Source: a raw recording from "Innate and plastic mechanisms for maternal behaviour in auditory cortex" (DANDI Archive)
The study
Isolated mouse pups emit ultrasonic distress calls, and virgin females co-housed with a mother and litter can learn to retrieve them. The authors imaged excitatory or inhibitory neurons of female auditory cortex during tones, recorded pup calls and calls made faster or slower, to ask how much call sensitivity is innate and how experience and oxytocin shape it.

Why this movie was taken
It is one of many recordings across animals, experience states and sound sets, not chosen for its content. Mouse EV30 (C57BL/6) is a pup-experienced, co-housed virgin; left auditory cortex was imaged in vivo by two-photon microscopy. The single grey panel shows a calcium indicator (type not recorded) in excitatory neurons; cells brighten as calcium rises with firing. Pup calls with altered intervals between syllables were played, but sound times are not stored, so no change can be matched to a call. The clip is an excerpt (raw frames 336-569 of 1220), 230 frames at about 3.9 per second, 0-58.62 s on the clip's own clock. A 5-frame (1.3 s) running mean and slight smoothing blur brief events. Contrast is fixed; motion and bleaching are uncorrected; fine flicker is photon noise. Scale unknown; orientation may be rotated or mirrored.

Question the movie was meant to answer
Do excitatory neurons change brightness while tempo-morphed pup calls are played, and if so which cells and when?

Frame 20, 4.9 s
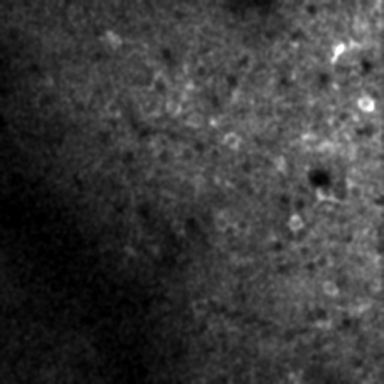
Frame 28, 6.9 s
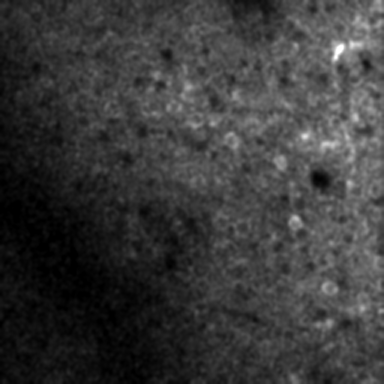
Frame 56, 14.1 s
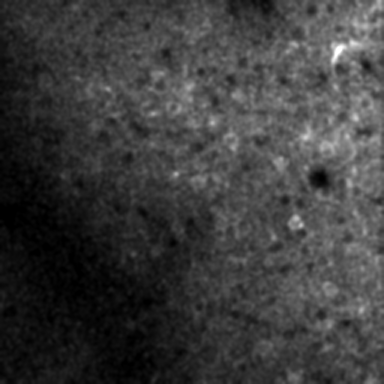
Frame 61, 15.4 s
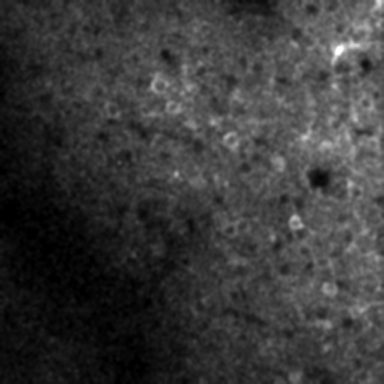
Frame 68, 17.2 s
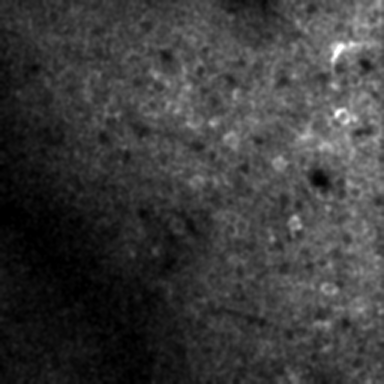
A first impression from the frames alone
Same-cell repeats fall near multiples of about ten seconds, hinting at a hidden trial rhythm. Seen (times from the notes and frames): the soma beside the ring well below the vessel is active near 31.5 and 41.5 s, the small body near 34 and 43.8 s, the neuron between the very bright process and the vessel near 17.4 and 47.4 s, and the far soma near 14.8 and 54.4 s. These gaps are roughly 10, 10, 30 and 40 s. Different cells also light near 4.4, 14.8, 24.9, 34.3, 43.8 and 54.4 s. Inference: sounds delivered on a fixed schedule could recruit different small subsets on different trials, so the movie may contain part of its missing stimulus log. A slow arousal rhythm is an alternative. The pattern was picked after the fact from few events, and other bursts (about 20, 27.7 and 31-33 s) do not share one phase, so chance is a serious rival.

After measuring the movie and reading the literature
Repeats near ten seconds miss likely sound times
Four brain cells in this clip flash again after about 10, 10, 30 and 40 seconds, and two sister recordings show a roughly ten-second rhythm that is probably the sound schedule, but most of this clip's flashes come just before the matching times, so they do not tell us when its pup calls were played.

The neurons in this clip fire rarely, so any order in their timing is worth testing. Two needed tests could not be run: the full 1220 frames were not supplied and no sound log exists. A third came out against a common rhythm: all 33 onsets together show no secure period (p=0.62 over all periods), and 13 of them come from one episode at about 30-36 s.

What is seen is real. Ring-shaped somata brighten for one to three seconds, drift is under half a pixel, and there are 32 strong brightenings and no equal dimmings. The four named repeats hold: 39, 39, 118 and 161 frames, all within two frames of a multiple of 40 (10.24 s). This is unusual (p=0.008 at 40 frames, 0.025 for any period) and survives in 7 of 8 detector versions, on three to seven gaps each. A stricter shuffle over all periods gives p=0.093. Running averages of five frames cannot create such gaps, but an excerpt of under six cycles can make a coincidence look regular.

A trial of 40 frames is very likely in the dataset. In the NV43 sweep movie the neuropil jumps at raw frames divisible by 40, 5 of 5 times. In one EV122 movie with tempo-changed calls, 25 of 45 same-cell gaps lie near multiples of 40, where 10 are expected, and 40 of 60 onsets follow the same grid by 0-11 frames, though mostly in three bursts. Recording lengths also fit whole 40-frame blocks. But 3 of 5 other movies, including both from this mouse, show nothing at 40 frames.

On that grid, sounds here would fall near 5.6, 15.9, 26.1, 36.4, 46.6 and 56.8 s. All 6 of the reader's bursts come 1.1-2.8 s earlier, and the four repeating cells sit at four different phases; only the cell near the vessel falls where a call response would.

I therefore read most bursts as spontaneous, with spacing by chance (60%). Sparse call responses at another phase or delay remain possible (22%) and the same-cell gaps speak for them; a slow arousal rhythm is less likely (15%). The grid and sound phase are inferred for this clip; cause is untested. The population-onset test also misses the known sweep rhythm, so its silence is weak evidence.

The source paper could not be opened. Of the papers opened, the nearest already states that repeated sounds recruit differing small ensembles; nothing new is established here.

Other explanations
(a) Sparse call-evoked responses on a 40-frame schedule, with sound at another phase or long cell-specific delays: about 22%. For: gaps of 39, 39, 118, 161 frames; 7 of 8 detector versions; same-cell recurrence in EV122 tempo calls. Against: EV122 tempo calls and NV43 sweeps point to phase 0-11, not 28-36; no 40-frame gap excess in the mouse's two other movies; four cells at four phases. Untested: all 1220 frames, sound log.
(b) Slow arousal or spontaneous population rhythm near 0.1 Hz: about 15%. For: clustered bursts in all movies. Against: best activity periods differ (41, 44, 57, 59, 64 frames in call movies). No pupil or running signal, so not testable.
(c) Motion, splice or display artefact: under 3%. Drift <=0.4 px, no duplicates, no negative events, ring-shaped somata. A 5-frame mean blurs onsets by up to about 2 frames but cannot make gaps of 39-161 frames. The excerpt matters more: 58.6 s holds under six 10 s cycles, and each repeating cell has two or three events.
Limit: the population-onset test misses the known NV43 rhythm (R40=0.16, p=0.47), so its null is weak. The neuropil and same-cell gap tests find it, the latter only at the lower threshold (4 of 8 versions).

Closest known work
Nearest opened: PMC12685297 (passages). Its introduction says repeats of one sound activate differing small ensembles in mouse auditory cortex. Same: different small subsets on different trials. Differs: tones, holography, known stimulus times. Left as new: nothing established; only the unproved idea of reading a lost sound schedule from the cells.
PMC2214813 (opened, passages): sounds strongly drive under 5% of neurons at any instant in awake rat auditory cortex. Same sparseness; cell-attached recording, rat.
PMC8387235 (opened, passages): rising single-unit and photometry responses to played pup calls in virgin left auditory cortex during co-housing. Same setting; no trial rhythm in the passages read.
PMC12866753 (abstract only): evoked versus spontaneous activity in mouse auditory cortex.
PMC5830453 (abstract only): sparse, variable responses to natural sounds.

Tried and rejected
Neuropil fold with phase-randomised null: replaced by an autoregressive null, under which only NV43 of 6 movies is significant. "Not robust to the detector" (my first version): withdrawn, 7 of 8 versions agree. Sweep-movie phase applied to the other five: ranks 5, 16, 6, 12, 19 of 40, suggestive at most. Population periodogram: main movie peaks at 57 frames, with a lesser peak at 40. rec_15980536 at phase 17 (t=8.4): picked from 40 phases, not relied on. EV30 rec_15980535 gaps favour 32 frames (p=0.034 over all periods): a different period, one of six movies tested. EV122 effect as motion or one burst: motion at onsets equals the average (0.45 v 0.44 px) and removing the largest burst leaves cos40=0.53; but the three bursts at raw 602, 686, 723 were not removed and cells within a burst are not independent. Not possible: all 1220 raw frames, sound log, pupil.

